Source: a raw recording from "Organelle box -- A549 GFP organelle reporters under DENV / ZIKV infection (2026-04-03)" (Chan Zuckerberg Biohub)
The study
Live A549 human lung adenocarcinoma cells, each well carrying one GFP-tagged organelle marker, were imaged in 3D every 6 h on a spinning-disk confocal: two uninfected wells, one with dengue virus and one with Zika virus.

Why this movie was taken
It is one of 8 dengue fields (well C1) filmed with this marker, beside 9 Zika fields (D1) and 18 uninfected fields (A1, B1), so that organelles can be compared across conditions. It was not chosen for what it shows and may be uneventful. Left: GFP-tagged LAMP1, a lysosome marker, as a maximum projection that may not span the whole cell depth (gamma 0.7; the brightest parts can saturate). Right: label-free phase of the same field, one plane. No channel reports which cells are infected. Four frames, at 0, 6, 12 and 18 h after the first; filming began a few hours after virus was added, exact delay and dose not given. 0.352 µm per pixel. Cells can move, divide or detach unseen between frames. Contrast is fixed; bleaching, drift and focus are uncorrected. Fields of one well may overlap and are not independent replicates.

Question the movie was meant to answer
Do the LAMP1 signal and the cells' shape, number or texture change over 18 h in the dengue well, and does any change differ from uninfected wells?

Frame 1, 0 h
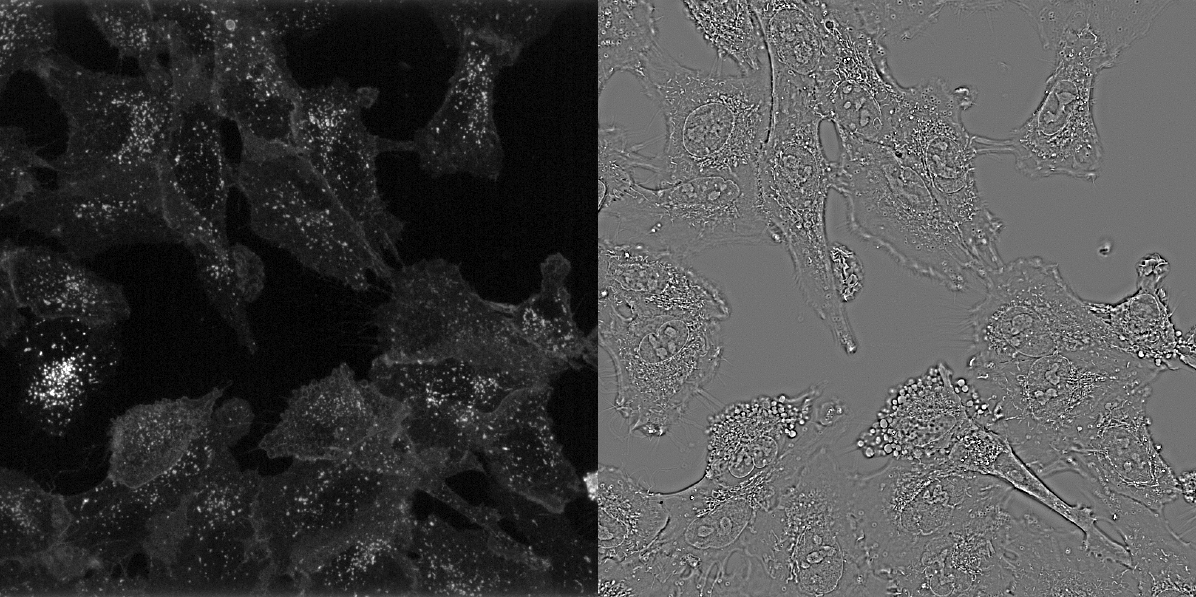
These A549 lung epithelial-type cells digest what they take in or recycle through lysosomes, whose membranes carry the glycoprotein LAMP1. Motors move lysosomes along microtubules between the cell centre and edge, and some LAMP1 passes through the plasma membrane. Dengue normally enters by endocytosis, fuses from acidifying endosomes and then replicates on ER membranes, so infection could alter lysosome number, position or size. LAMP1-GFP shows where these membranes are, but not their acidity or digestive activity, nor which cells are infected.

At this first time point, hours after virus addition, most cells are spread, attached and in contact with neighbours, with intact nuclei and nucleoli in phase. Their lysosomes are discrete puncta, often gathered beside the nucleus with others scattered outward, while a faint LAMP1 haze outlines cell surfaces. One cell at the edge of the open space has far brighter lysosomes yet looks ordinarily flat in phase, so it probably expresses more tagged protein or carries a larger lysosome load. A few cells are already contracted and edged with round blebs; their LAMP1 is more diffuse, with fine puncta, perhaps partly because thicker cells stack more membrane in the projection. Blebbing suggests stress, early death or incomplete spreading, and cannot be assigned to dengue without the uninfected wells.

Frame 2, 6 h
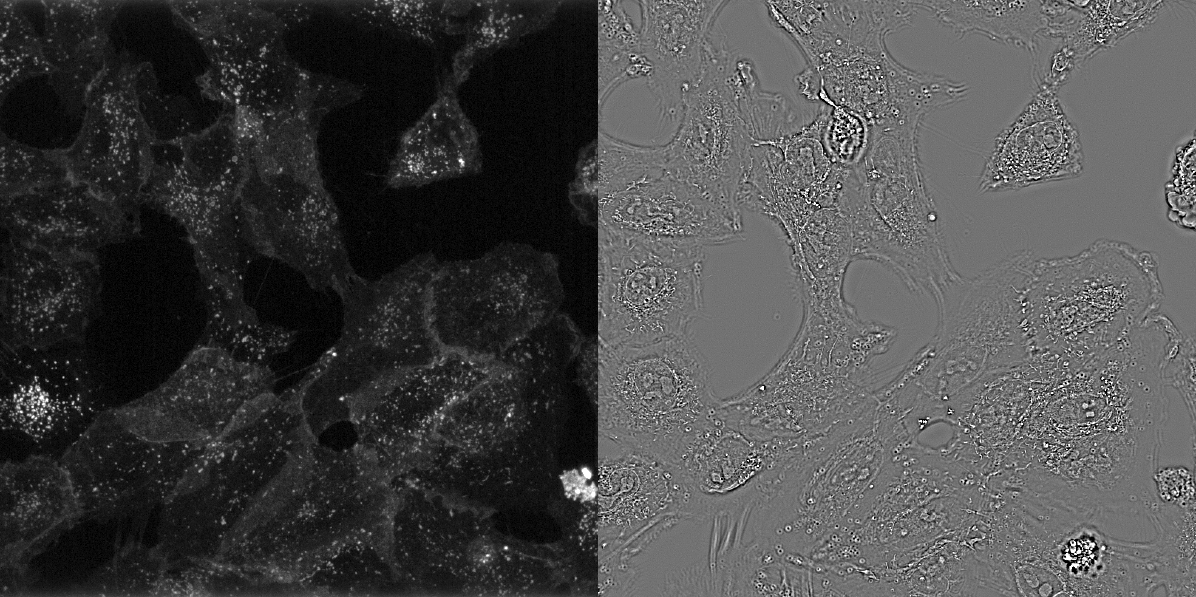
The cells have mostly kept migrating and spreading, and their lysosomal system looks much the same. Neighbours have bridged much of the central gap, with thin membrane strands crossing what remains, while the isolated cell has lost its side contact and become triangular. Flat, LAMP1-outlined cells now occupy the sites of the large blebbing cells. These are probably the same cells respread, which makes early death less likely than the first note allowed, though replacement over 6 h cannot be excluded.

Most lysosomes remain discrete puncta, clustered near nuclei or scattered. One or two appear as small rings, perhaps swollen endolysosomes whose lumen can be resolved, but a similar ring was present at 0 h. The unusually bright cell keeps its dense cluster beside a nucleus with large nucleoli, consistent with a lasting difference in tag expression or lysosome load.

Several compact, refractile cells now sit among or on the spread cells. Their coarse contents and blebs suggest stress, death or detachment more than mitosis. One, a knobbly, very LAMP1-bright body that was already partly in view at the field's edge at 0 h, is probably dead or dying. Neither the rounding nor the rings can be attributed to dengue from this field alone.

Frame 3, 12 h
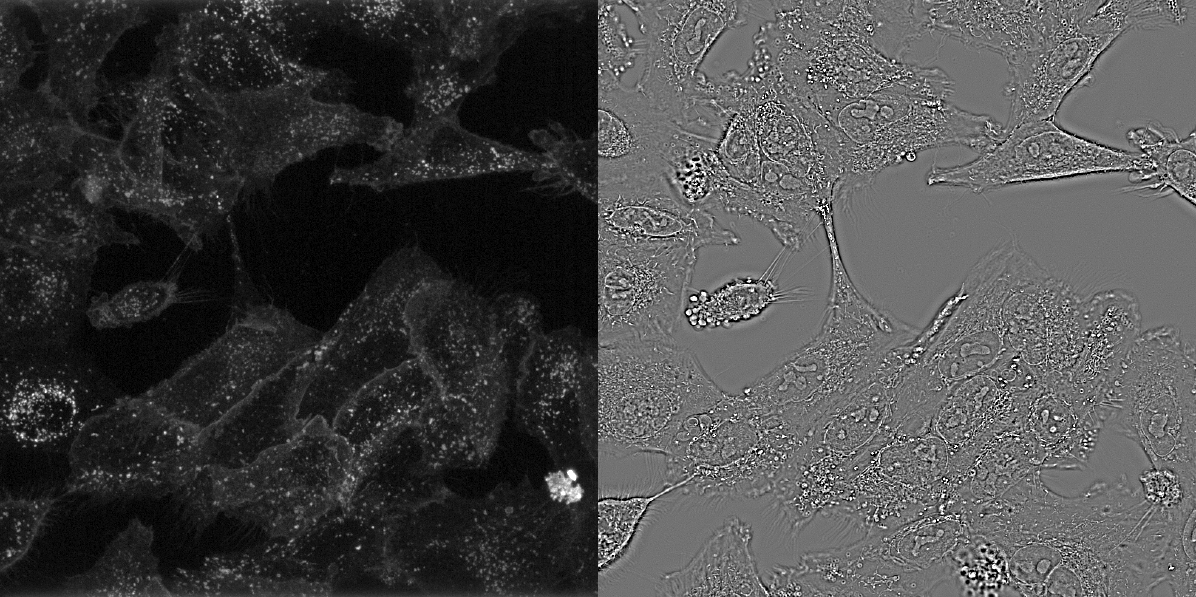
The unusually bright cell is probably preparing to divide: its nucleus has lost the large nucleoli seen at 0 and 6 h and is filled with coarse granules inside a still visible rim, as expected when chromatin condenses and nucleoli disperse in late G2 or prophase. Neighbouring nuclei keep sharp nucleoli, so focus alone is an unlikely explanation. The cell's dense lysosome cluster has opened into a ring about 20–24 µm across around this nucleus, so its lysosomes have redistributed.

Elsewhere the cells keep migrating, and contacts prove temporary: the broad bridge across the central gap has thinned to a narrow tether. Fine retraction fibres fringe several margins, as expected when actomyosin pulls an edge back from sites that still adhere. The triangular cell has elongated and touches a spiky neighbour, which lies where a blebbed, contracted cell sat at the edge at 6 h and may be that cell partly respread. In the gap, a small contracted cell is edged with blebs and held by fibres; it could be dying, detaching or withdrawing reversibly.

Lysosomes remain mostly discrete puncta, with no field-wide swelling or clustering. The compact, LAMP1-bright body persists without respreading, making mitosis unlikely; it is probably a dying or dead cell. None of this identifies a dengue effect without the uninfected fields.

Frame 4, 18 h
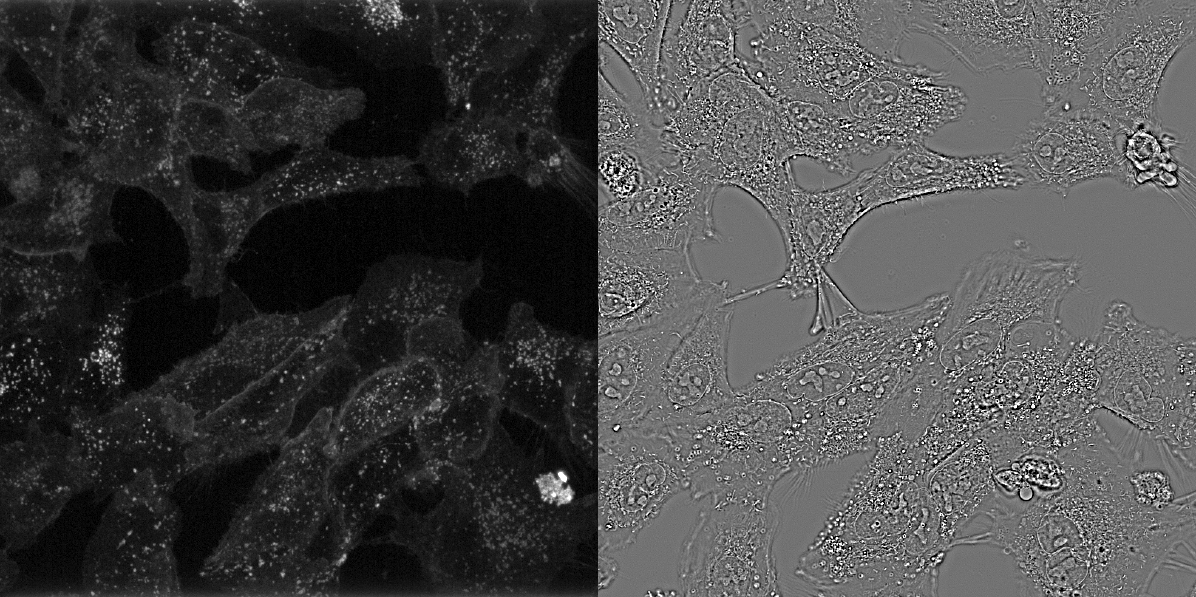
The unusually bright cell has very probably divided: where one granular, nucleolus-poor nucleus lay inside a ring of lysosomes, two nuclei with re-formed nucleoli now lie side by side, each with its own group of bright lysosomes. This follows from the prophase-like nucleus at 12 h and fits daughters sharing the parent's lysosomes, though cytokinesis was not caught and one nucleus is cut by the edge.

Around the central gap, a cell body now lies where only a thin tether ran, still anchored by taut fibres, and an elongated neighbour stretches beside it. Below, a cell pushes a broad, ribbed lamella into open space. The blebbed cell is gone from its site; it may have respread or detached. Near the triangular cell's former place sit a flat cell and a contracted, refractile one; which was the triangular or spiky cell cannot be told after 6 h of movement.

Several lower cells are crowded with refractile granules, more than at 6 h and slightly more than at 12 h. LAMP1 shows no matching large rings, so they may be lipid droplets or other vesicles, although focus and cell thickness contribute. The compact LAMP1-bright body persists, supporting a dead or dying cell. Over 18 h, this field shows motility, probable division and scattered rounding but no progressive field-wide lysosomal change or cell loss.

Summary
A549 cells migrate, divide and make and break contacts while lysosomes carry out digestion and recycling. LAMP1-GFP reports where lysosomal membrane lies, plus a faint cell-surface pool, but not acidity, degradation or infection. At 0 h most cells were spread, with punctate lysosomes near nuclei and outward, while a few were contracted and blebbed. By 6 h flat cells occupied the blebbers' sites, probably after respreading, and neighbours had bridged the central gap. By 12 h that bridge had thinned to a tether, margins bore retraction fibres, and a small blebbed cell sat in the gap. By 18 h a cell body lay over the tether's path, another cell had extended a ribbed lamella, and the blebbed cell had left its site. One unusually LAMP1-bright cell very probably divided: its dense cluster (0–6 h) became a ring around a prophase-like nucleus (12 h), then two groups beside two nuclei (18 h). Most other lysosomes stayed punctate.

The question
Partly. Within this field, LAMP1 shows no progressive brightening, swelling or clustering: mean signal over cell area fell about 12% and puncta per cell area about 14% from 0 to 18 h. Three uninfected fields changed by −3 to −14% in signal and −22 to −35% in puncta density, and two more dengue fields by −8 to +9% and −17 to +2%, so no clear dengue-specific lysosomal loss or gain appears. Cells round, bleb or die here, but refractile or beaded cells also occur without virus. Cell cover rose only from 72 to 77% here, against gains of 15 to 24 points in the uninfected fields; another dengue field gained 26, so this is not consistent. Refractile granules in phase rose in this field and in one other dengue field, but not in a third or consistently in the uninfected ones. This is suggestive only, because focus shifts between time points, fields of one well are not independent and infected cells are unmarked. Elsewhere, dengue-infected A549 cells had visibly lost one host protein by 24 h and almost all of it by 48 h (PMC3966871), so 18 h may precede stronger effects. Segmented measurements across all wells are needed.

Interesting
1. Large blebbers at 0 h seem to give way to flat cells by 6 h. Another dengue field has beaded cells that hold their place for 12 h, with flat cells at that site by 18 h. Blebbing may be reversible contractility rather than death; in other cells it stops as they attach and spread (PMC6414319). Moderate confidence, because 6 h gaps permit replacement; minute-scale imaging with annexin V and a membrane-impermeant dye would test it.

2. Compact refractile bodies differ in LAMP1: one near the edge is very bright at every time point, partly cut off at 0 h, while the body among the lower cells is dim at 18 h. The bright one may be a corpse retaining tagged membrane, the dim one a different death stage or a low expressor. The difference is clear, its cause uncertain; viability dyes, a caspase reporter and a second lysosome marker could separate these.

3. The bright cell's lysosomes encircled its nucleus as its nucleoli disappeared, and two bright groups followed. Lysosomes may disperse around the nucleus on entry to mitosis and then be shared between daughters. Division is well supported, the lysosome sequence rests on one cell; very bright cells also occur in an uninfected field, so brightness is not a dengue sign. Lineage tracking with a nuclear marker would test it.

